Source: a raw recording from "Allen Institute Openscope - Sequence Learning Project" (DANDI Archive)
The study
Head-fixed mice on a running wheel passively watch three 2 s natural movie clips (A, B, C) while two-photon microscopy images four visual cortical areas at two depths each. Random-order sessions come before and after training on A-B-C, to ask whether neurons come to predict a learned sequence.

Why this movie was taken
One of many recordings; a random-order session with no earlier training on record, 20 min in. Awake male mouse 684475, 101 days, Cux2-CreERT2;Camk2a-tTA;Ai93; lateromedial visual cortex (LM), 175 µm deep. GCaMP6f in upper-layer excitatory neurons brightens when a cell fires. Left: fluorescence, fixed contrast. Right: dF/F against each pixel's clip median, black 0% to white +61%; flickering speckle is noise. 142 frames, 0-59.26 s, about 0.42 s apart, each averaging 4 raw frames; motion-corrected, smoothed; 1.21 µm pixels. Onsets (s): A 0.8, 32.8, 34.8, 38.8, 42.8, 46.8; B 4.8, 6.8, 18.8, 20.8, 24.8, 52.8; C 2.8, 8.8, 12.8, 14.8, 16.8, 26.8, 28.8, 36.8, 44.8, 48.8, 50.8; grey -1.2, 10.8, 22.8, 30.8, 40.8, 54.8, 56.8, 58.8. Running (cm/s): 5 falling to 1 by 9 s, 0 until 24 s, 3 at 24-27 s, 21-40 at 27-45 s, 53-60 at 45-54 s, then 24-32.

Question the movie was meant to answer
Which cells, if any, change brightness, when, and does this relate to clips, grey screen or running?

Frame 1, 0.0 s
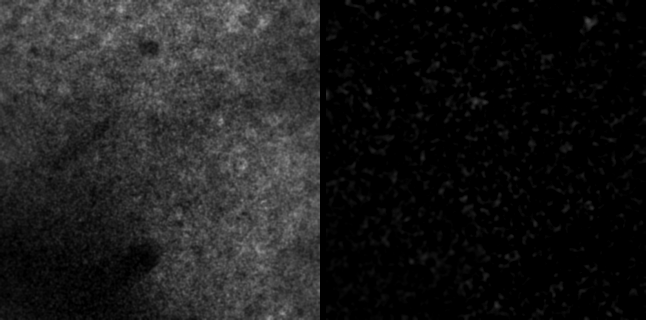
These are layer 2/3 excitatory neurons of LM, a higher visual area that receives strong input from primary visual cortex. When a cell fires, calcium enters through voltage-gated channels, binds GCaMP6f and brightens the soma within a fraction of a second; the signal then fades over roughly a second as calcium is cleared. In other recordings, upper-layer cells fire sparsely, each preferring particular image features, while running and arousal adjust their gain. This session asks how the cells respond to clips in random order, before any training could build expectation.

At this moment the screen is grey, 0.8 s before clip A, and the mouse is walking slowly. The population is close to baseline: dF/F is mostly noise, with only a couple of faint, soma-sized patches that may be weak activity or residual calcium from earlier spikes. Resting fluorescence comes largely from a diffuse mesh of dendrites and axons, in which a few somata appear as rings because the indicator is kept out of the nucleus. Blood vessels contain no indicator, so they probably make the dark round spots and oblique streak; the broad dim zone is probably shadowed by a larger vessel above, so activity there will be harder to detect.

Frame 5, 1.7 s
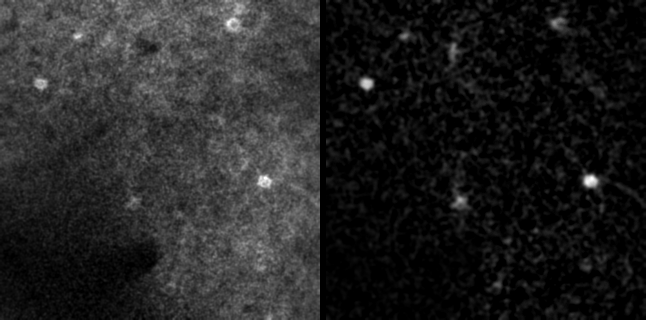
A sparse group of layer 2/3 neurons fires about 0.5-0.9 s into clip A. The population was still near baseline at 1.3 s; by 1.7 s two well-separated somata are bright. A third beside the vessel shadow, and a few others nearer the top, rise more weakly. The steep rise within one frame step, to about 50% dF/F, suggests several closely spaced spikes in the strongest cells. A thin process lit near the right-hand cell is probably its dendrite or axon, though the connection is not resolved.

Neurons in other higher visual areas follow a movie with a lag of about 0.1 s (PMC10619982), so this delay fits a feature arriving partway through the clip better than its onset. Chance co-activity remains possible until A repeats at 32.8 s. The mouse is only walking slowly, so running is an unlikely trigger. The dF/F background also lifts slightly, perhaps from neuropil input; the resting rings and vessels look unchanged, so nothing points to a shift in depth.

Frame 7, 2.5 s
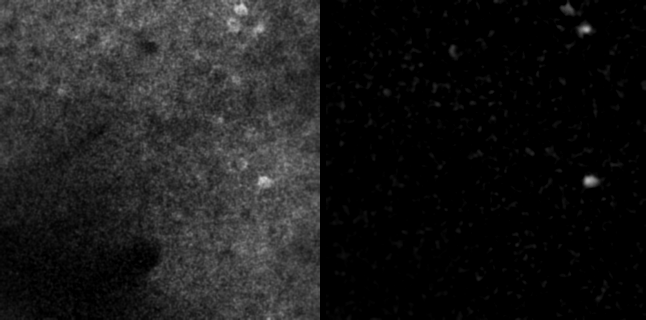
Activity passes from one small set of LM neurons to another as clip A plays on, which is what you would expect if each cell follows a different feature of the film. By 2.1 s, 1.3 s into the clip, the left-hand cell and the one beside the vessel shadow are almost back to baseline. The right-hand soma has climbed past the top of the dF/F scale, so it probably kept spiking, and a cell at the top edge has flared within one frame step. By 2.5 s both are dimming, consistent with firing that has slowed or stopped while calcium is cleared, and a neighbour of the top cell is rising.

At 2.1 s two short processes, probably dendrites, join the right-hand soma. The longer process seen at 1.7 s is still faintly lit beyond it, so it may be a further neurite of the same cell. All of them are gone by 2.5 s, before the soma has faded. The diffuse background also falls to its lowest level so far, suggesting less neuropil activity late in the clip.

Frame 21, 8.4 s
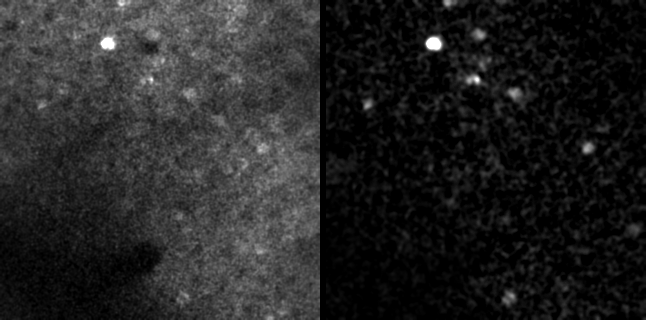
LM neurons now show clip-locked firing: clip B plays twice in a row, and the same sequence of cells appears both times. A soma beside the vessel shadow is bright 0.2-0.3 s into each B (5.0 and 7.1 s). Two cells above the shadow are faintly active 0.7 s into the first (5.5 s) and again 0.8 s into the second (7.6 s), the left one more weakly. A different group is lit at 1.5 s (6.3 s) and again at 1.6 s (8.4 s), including the very bright upper-left soma and three neighbours to its right. In the sampled frames these late cells are near baseline at 7.6 s, so they fired anew rather than retaining calcium. The mouse is slowing, so running cannot easily explain this. Probably each cell follows a feature within the film.

The late-B group is stronger on the repeat, which could reflect trial-to-trial variability or sampling 0.1 s later in a steep rise. Clip C (2.8-4.8 s) recruited a mostly different set: the ring-shaped top cell at 3.4 s, then an upper corner cell that saturated at 3.8-4.2 s while a cell in the vessel shadow rose with it. The bottom cell lit late in C returns late in the second B, so selectivity is not absolute. Repeats of B from 18.8 s will test this.

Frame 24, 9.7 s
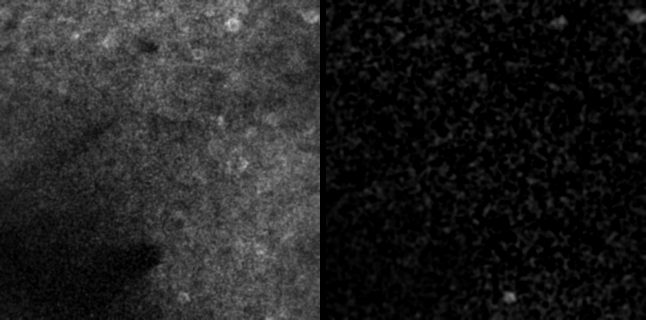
The late-B group falls silent as clip B gives way to C at 8.8 s, and few cells replace it. The upper-left soma drops from above the dF/F scale at 8.4 s to faint at 9.2 s, and its neighbours fade too. This decay suits GCaMP6f as calcium is pumped out, with little further spiking. One central soma lights only at 8.8 s, probably from the end of B or the switch itself, since C has barely begun.

C then evokes a weak response: the ring-shaped top cell seen in the first C rises faintly at 0.4-0.9 s into this one, roughly matching its earlier timing. The upper corner cell that saturated in the first C also begins to brighten, and the bottom cell, dark at 9.2 s, fires anew by 9.7 s, adding to evidence that it is not selective for one moment in one clip.

The mouse stops walking around 9 s, so lower arousal could contribute to the quiet, but the clip change alone could explain it.

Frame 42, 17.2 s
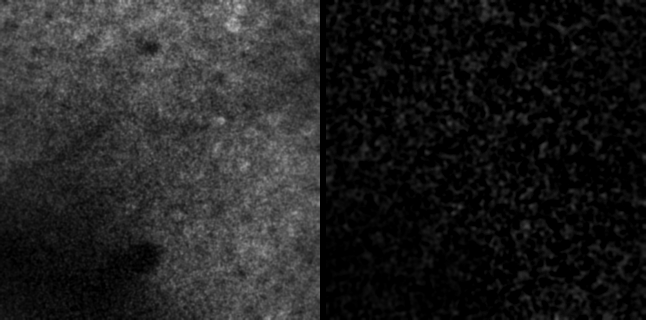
LM neurons keep firing in small groups even though the mouse is stationary, so running is not needed to drive them. The upper corner cell saturates 1.3 s into C (10.1 s), as it did 1.0-1.4 s into the first C, and flares again 1.1 s into the C after grey (13.9 s); the vessel-shadow cell rises at nearly the same phase each time. The ring-shaped top cell also rises 0.6 s into that C (13.4 s), with a small cell below it that lit at this phase of the first C. A brighter neighbour and a second cell below join them, but both were already active in grey (11.8-12.6 s), so C did not start their firing.

The bottom cell fires late in both clips (10.5 and 14.7 s), more weakly the second time. When C repeats straight away, the corner cell reaches only about a quarter of the dF/F it had two clips earlier (16.0 s), which could reflect adaptation, low arousal or trial variability. Instead one upper-central soma, silent until now, saturates at 1.6 s (16.4 s) and drops below a third within one frame step. Nothing in the earlier C clips predicted this burst, so it may be spontaneous. By 17.2 s, 0.4 s into the third consecutive C, the population is quiet, which may simply be too early for the mid-C cells.

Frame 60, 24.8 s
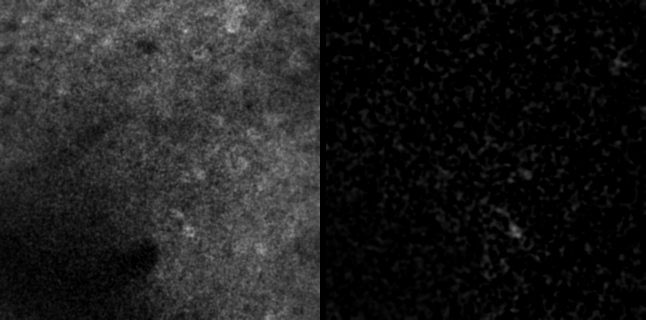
A third consecutive clip C leaves LM almost silent, and B then brings its groups back, all in a stationary mouse. The corner and vessel-shadow cells, which fired 1.0-1.5 s into earlier C clips, stay near baseline through this one, having already weakened in the one before. Adaptation to repetition is plausible, though low arousal or chance would look the same.

The soma beside the vessel shadow fires within 0.5 s of both B onsets (19.3 and 21.0 s), as in the first two B clips, so it probably follows early B rather than the end of the preceding clip. A cell above the shadow then fires at 1.4-1.5 s in both (20.2 and 22.3 s), and an upper-central soma follows at 1.8-1.9 s (20.6 and 22.7 s). The upper-left soma that lit at 1.5 s into the very first B joins clearly only the second time, and a top cell lit 1.0 s into the first B does not return, so timing recurs while the active set varies.

In grey (23.5 s) these cells fall silent, as calcium clears without renewed drive. By 24.8 s the cell beside the shadow rises weakly again, with a few others. That frame overlaps B's onset, so early-B drive is the simplest reading; renewed walking could add to it.

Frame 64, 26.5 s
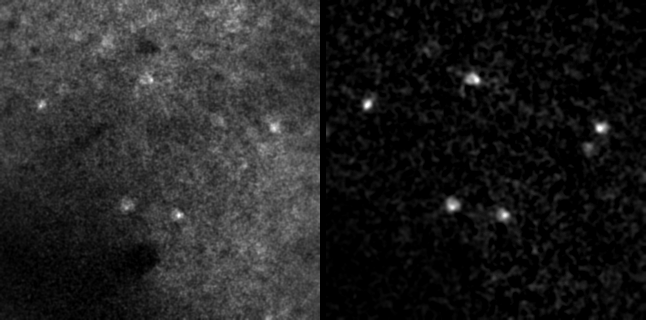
LM neurons hand activity from one small group to another as clip B plays, ending in the strongest late-B volley since the mouse first stopped. The left of the two cells above the vessel shadow and the soma beside it peak 0.4 s into B. By 0.8 s they have faded and an upper-central cell and a right-hand cell are active. At 1.3 s, different neighbours of the right-hand and shadow-side cells are rising, along with a cell above the shadow. By 1.7 s these are bright, joined by an upper-central soma and a soma on the upper left that climbed steeply. Both had fired at the end of earlier B clips, but neither is the very bright upper-left soma of 8.4 s, which stays near baseline here. Late B therefore recruits a partly fixed, partly varying set.

The shadow-side soma has now fired within the first 0.5 s of all five B clips, in walking and stationary states, so it is a dependable early-B cell.

Such ordered turnover during steady slow walking fits film content better than running. Walking could still raise overall gain and strengthen the volley.

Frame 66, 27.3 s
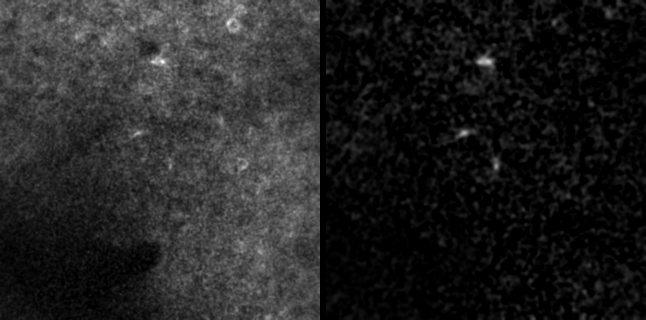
The late-B neurons go quiet together as C replaces B at 26.8 s, and C initially drives little. The bright somata of 26.5 s lose roughly three quarters of their dF/F by 26.9 s, leaving only faint remnants at the upper-central cell and a few others. In other GCaMP6f mice the signal halves within 0.14-0.35 s after a visual response (PMC4177405), so spiking that simply stopped at the clip change is enough to explain this.

By 27.3 s, 0.5 s into C, a compact structure beside the upper vessel has brightened further from its faint signal at 26.9 s, and two short, elongated patches have appeared nearer the centre. Their narrow shapes suggest dendrites or the edges of somata that are only partly in the focal plane; vessels and resting rings keep their usual contrast, so activity is the likelier source. The ring-shaped top cell, which fired at about this point in earlier C clips, shows little dF/F rise, so its C response is not reliable. The mouse speeds from walking to running around 27 s, but running onset has not visibly produced widespread somatic activation.

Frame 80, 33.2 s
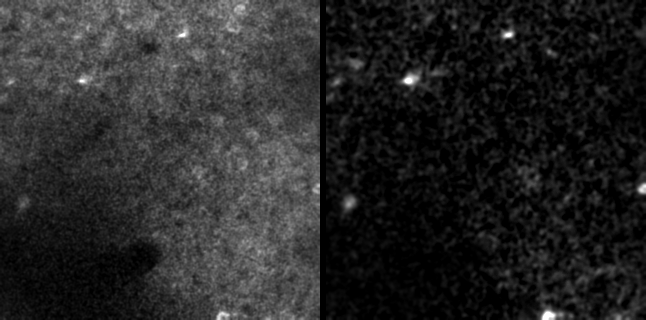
LM neurons again keep time with the film, now in a running mouse, and C ends in a strong late volley. The upper corner cell and the cell in the vessel shadow are active 1.4 s into the first C (28.2 s) and brighter 1.5 s into the second (30.3 s), close to their earlier times; the shadow cell nearly fades in between. The ring-shaped top cell, quiet 0.5 s into the first C, jumps to the top of the dF/F scale as that clip ends (28.6 s), together with a second top-edge cell. Both fade through 29.4 s and flare again at the end of the next C (30.7 s). The ring-shaped cell therefore has a late-C response besides its weaker early one, and the fresh rise at the same phase fits film drive.

A few other cells are lit 0.3 s into grey (31.1 s), probably from late C or its offset. By 32.4 s almost everything is silent despite running, so locomotion alone does not drive these cells.

Clip A then recruits several scattered cells within 0.4 s, including a strong upper-left one and one at the bottom. The bottom cell and a lower-left cell had risen faintly 0.5 s into the first A, so part of this volley may be a repeat, much stronger now. Running gain, recovery during grey or a more excitable network state could each have amplified it.

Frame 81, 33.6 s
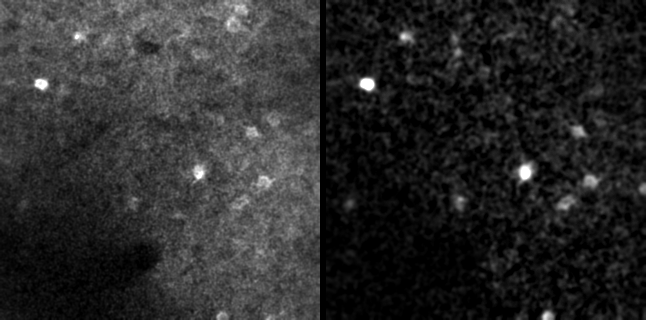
Clip A now brings on a fresh group of LM neurons 0.8 s in, part of it repeating its first response. A left-hand soma jumps from near baseline past the top of the dF/F scale, and a weaker cell beside the vessel shadow rises with it, as both did 0.9 s into the first A when the mouse walked slowly. A feature at this phase of the film therefore explains them better than running. The right-hand soma that was bright in the first A is only beginning to rise. The other saturating cell, a right-of-centre soma, stayed silent in the first A, so it is a new recruit; running gain, network state or trial variability may have brought it in. Several right-hand cells rise weakly too.

The early group fades unevenly: within one frame step the bottom and right-edge cells keep over half of their dF/F, while the upper-left and top cells keep only a fifth to a third. GCaMP6f loses half its signal in 0.14-0.35 s after visual responses in other mice (PMC4177405), so both rates fit calcium clearance. The difference probably reflects when each cell stopped spiking.

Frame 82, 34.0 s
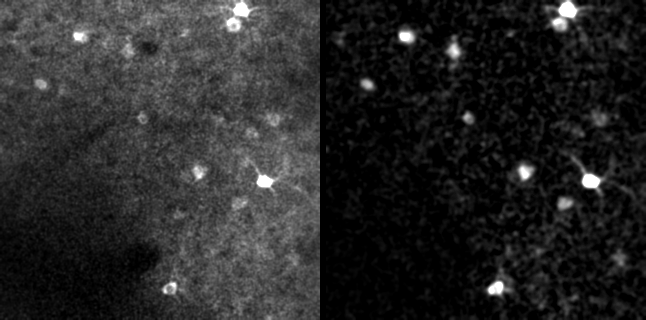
Clip A's second showing now follows the first into its next phase: LM passes activity to another set of cells 1.2 s in. The right-hand soma, only weakly active at 33.6 s, exceeds the dF/F scale, and the top-edge cell flares from near baseline with the ring-shaped top cell rising beside it. The same three cells lit at 0.9-1.3 s into the first A, during slow walking, which strengthens the case for film-locked firing. The left-hand cell and several others fade meanwhile, so a uniform running-related gain increase cannot explain the change.

The right-hand soma shows short processes joined to it, probably proximal dendrites filled with calcium as spikes travel back into them. Such a large rise fits a burst.

A ring-shaped cell below the vessel shadow and two upper cells also brighten. Faint traces of them appeared at the same phase of the first A, about 15% dF/F against 70% now for the lower one, so the film feature was probably already driving them. Running gain, recovery during grey or a more responsive network state may have amplified that drive.

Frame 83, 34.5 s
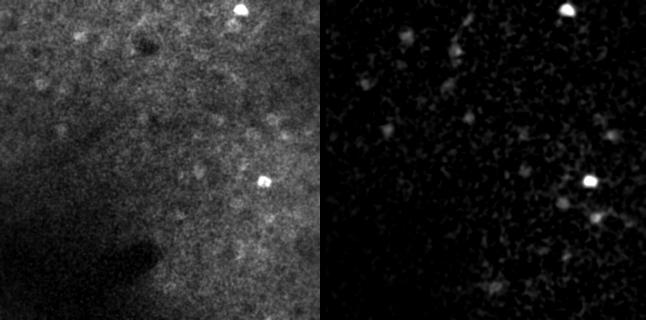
The 1.2 s volley collapses as clip A nears its end, and few LM neurons replace it. By 34.5 s, 1.7 s into A, the ring-shaped cell below the vessel shadow, the right-of-centre cell and the upper-left cells have lost most of their signal, so their firing has probably slowed or stopped while calcium is cleared. The top-edge and right-hand somata still exceed the dF/F scale, but the right-hand one's dimmer centre in raw fluorescence suggests it is falling from its peak, as both were at this phase of the first A.

The match is imperfect: the top-edge cell's neighbour that rose at 1.7 s then stays silent now, and the ring-shaped top cell that accompanied the volley has faded. Only weak newcomers appear, the clearest just below the right-hand soma, with a fainter one at the left of the pair above the vessel shadow, despite continued running.

The dendrites disappear before their somata, as they did late in the first A. Thin processes often clear calcium faster because of their large surface for their volume.

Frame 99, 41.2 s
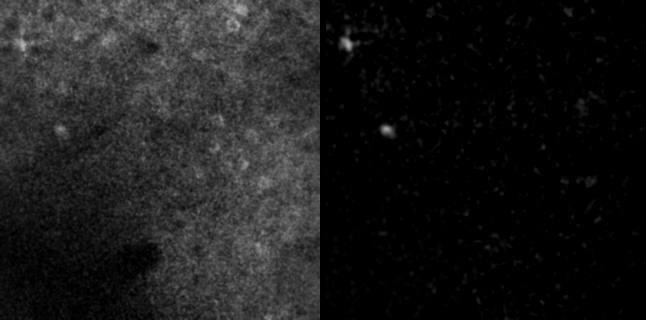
Clip A again drives the same LM cells in nearly the same order, the strongest evidence so far for film-locked firing. The right-hand soma is bright with filled dendrites 0.9 s into the second consecutive A (35.7 s), fades by 1.8 s, is silent in C and 0.3 s into the next A, then exceeds the dF/F scale at 1.1 s (39.9 s). The ring-shaped cell below the vessel shadow and the top-edge cell are bright with it. The left-hand cell, strong at 0.9 s in the first of these clips, reaches only a third of that in the next at both 0.7 and 1.1 s, so strength varies even where timing holds.

Dendrites again fade before the soma late in A, consistent with faster calcium clearance in thin processes.

C at 1.0 s (37.8 s) evokes little despite running, so locomotion cannot explain the A volleys. At 1.4-1.9 s (38.2-38.7 s) C again drives the vessel-shadow cell, with the second top-edge cell late, while the corner cell stays weak.

By 0.4 s into grey the A group has gone. The left cell of the pair above the vessel shadow, which lit late in each of the last three A clips, is still bright; a cell near the upper-left corner with processes joins it, perhaps an offset response or spontaneous firing.

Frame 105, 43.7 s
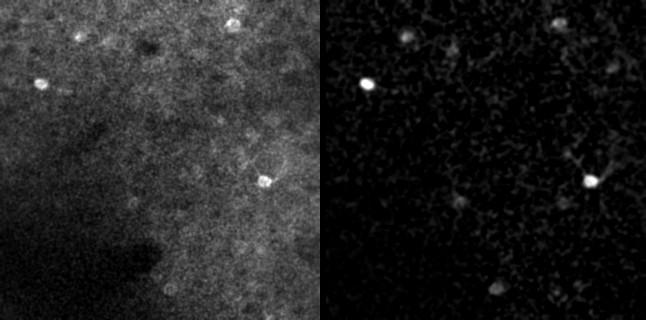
Clip A again recruits its mid-film group in LM, for the fifth time, after a near-silent grey period. The two cells still lit at 41.2 s fade within one or two frame steps, and by 42.0 s no soma is clearly active although the mouse is running fast. One upper-right cell then fires in grey (42.4 s), before A begins, so the film cannot have triggered it.

By 0.5 s A has recruited only weak, scattered cells, but two of them, at the lower left and right edge, have lit 0.3-0.5 s into every A since 32.8 s. They are a small early-A response, whereas the strong upper-left cell of the 33.2 s volley has not returned. At 0.9 s, left-hand and right-hand somata jump from near baseline past the dF/F scale, probably by bursting. The right-hand cell's proximal dendrites fill too, as in earlier A clips. The ring-shaped top cell, one below the vessel shadow and an upper-left cell join more weakly; the top cell also fires in C, so it is not C-specific.

The diffuse background reaches its lowest level of the movie in grey and rises around A's onset, probably reflecting neuropil input, since the resting rings and vessels do not change with it.

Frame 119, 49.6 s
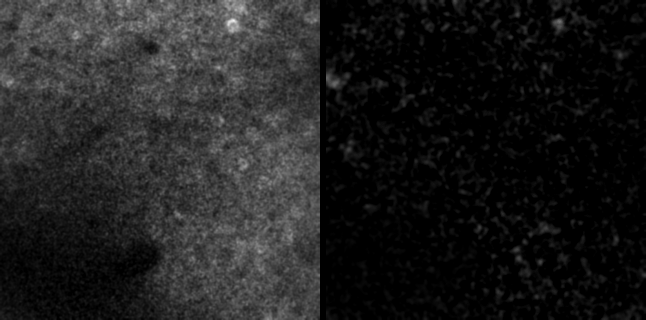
LM neurons run through clip A's mid and late phases twice with nearly the same cells, and fall quiet early in each C. In both clips the right-hand soma passes the dF/F scale with filled dendrites at 1.1-1.3 s (44.1 and 47.9 s), and the top-edge cell and the one below the vessel shadow flare with it. At 1.8 s (44.6 s) the right-hand soma remains bright without its dendrites, and a cell just below it and the left cell of the pair above the vessel shadow are active; all return at the end of the next A (48.8 s). The cell below, a weak newcomer at 34.5 s, therefore probably belongs to the late-A group.

The left-hand cell is weaker on the repeat, while the lower cell holds its strength, so adaptation would have to be cell-specific; ordinary variability is as likely. Sprinting at 53-60 cm/s did not visibly strengthen the repeat, nor drive cells 1.0 s (45.8 s) or 0.8 s (49.6 s) into C, when only the ring-shaped top cell, in the second, and a left-edge patch are faintly raised. Half a second later the first C drives the corner and vessel-shadow cells (46.2 s) and then the second top-edge cell (46.7 s), as in most earlier C clips.

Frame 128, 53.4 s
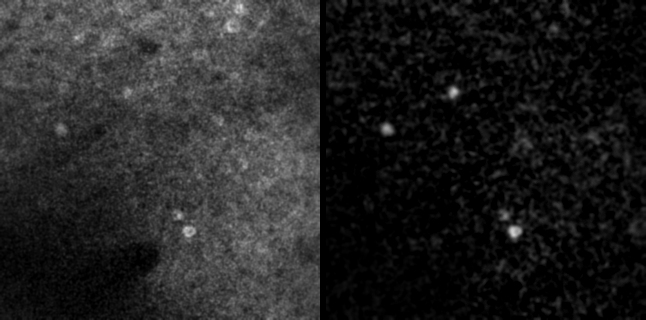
LM neurons repeat the mid-to-late C response, then switch to an early-B group. The upper corner cell peaks 1.2 s into the first C (50.0 s) and the vessel-shadow cell at 1.6 s (50.4 s); both have faded by 51.3 s and return 1.3 s into the second (52.1 s). They were active at this phase in nearly every earlier C, so this part of the film probably drives them with variable strength. The second top-edge cell, which lit at the end of several earlier C clips, flares at the end of both, starting 1.7 s into the second, so it follows late C rather than the change of clip.

By 53.0 s, only 0.2 s into B, the soma beside the shadow exceeds the dF/F scale, then dims by 53.4 s as a near neighbour joins. It has fired in the first 0.5 s of all six B clips, whether C, B or grey came before, so early B explains it better than the end of the preceding clip. Two cells above the shadow rise by 0.6 s, the pair seen in the first B clips.

Sprinting continues throughout, so it cannot explain this turnover.

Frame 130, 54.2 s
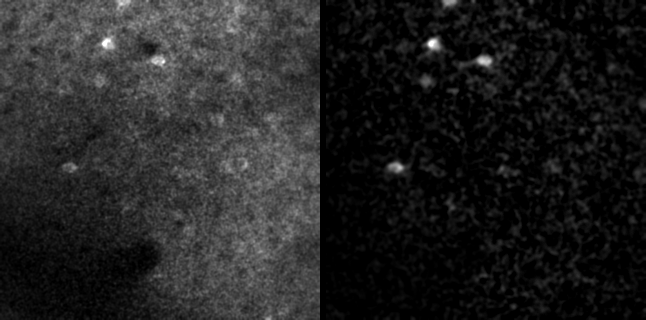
LM neurons finish the handover from early B to late B. By 1.0 s into the clip (53.8 s), the soma beside the vessel shadow and its neighbour are nearly back to baseline, while the right of the two cells above the shadow stays lit and the left one has gone dark, so the pair probably keeps different firing durations. A right-edge cell is lit only then, as it was 0.8-1.1 s into three earlier B clips. By 1.4 s (54.2 s) these are dark and a new set has jumped up within one frame step: the upper-left soma, a neighbour beside the small vessel with a filled process, probably its dendrite, a top-edge cell, and another cell above the shadow. A weaker soma joins below.

The upper-left soma is the one that fired at 1.5-1.6 s into three earlier B clips, in slow-walking and stationary states, so film content explains it better than sprinting. It was weak or silent in the other two, and its partners still vary. The left cell of the pair falls from 35% dF/F to 5% in one frame step, a drop GCaMP6f can make once spiking stops.

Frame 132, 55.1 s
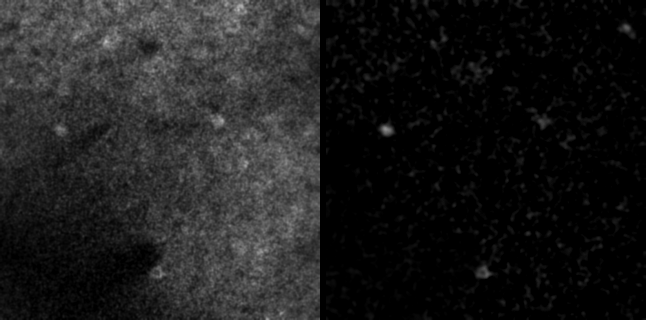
LM neurons pass activity to one last group before clip B ends, then mostly fall silent as the screen turns grey at 54.8 s. By 54.6 s, 1.8 s into B, the upper-left soma is fading, the neighbour with the filled process is nearly gone and the cell above the vessel shadow is dark. Four somata from upper-centre to the right have risen from near baseline, one as a clear ring because the indicator stays out of its nucleus. The upper-central one has fired near the end of every B clip, so late B probably contains at least two successive features, and sampling time may explain some of its varying partners. The mouse slows from its sprint around 54 s, so arousal could also contribute.

By 55.1 s, 0.3 s into grey, this group has collapsed to a faint remnant at the ring, as expected when drive ends. The left cell of the pair above the shadow and one at the shadow's lower edge are newly lit. The former also rose after two earlier changes from film to grey (11.3 and 31.9 s), so an offset response is plausible, though it fires in late A and early B as well. A cell close to the upper corner, not the C-driven corner cell, rose before grey, so screen offset did not start its firing.

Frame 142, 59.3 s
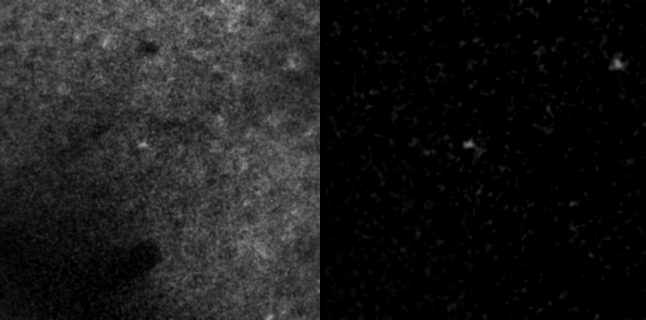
LM falls nearly silent once the film drive is gone, leaving only sparse, probably spontaneous firing. The cell near the corner and the one at the shadow's edge are dark by 55.9 s, but the left cell of the pair above the shadow is still lit 1.1 s into grey and fades by 56.3 s, so it probably fired last. It stays quiet when grey simply continues at 56.8 s. Apart from a brief top-edge spot at 56.3 s, no soma is clearly active through 57.2 s, although the mouse is still running at 24-32 cm/s. The diffuse background is also low, as in earlier grey, consistent with weaker neuropil input.

A central structure then rises weakly at 58.0 s and is brighter at 59.3 s, when an upper-right cell, faint at 58.4 s, is also lit. The latter is the same cell that fired late in grey at 42.4 s. Both began before 58.8 s with the screen unchanged, so no visual event explains them.

Across the movie, small groups follow recurring phases of the clips, with variable strength; grey is mostly quiet, and running alone does not activate the population. With no training on record, this shows film selectivity, not prediction.

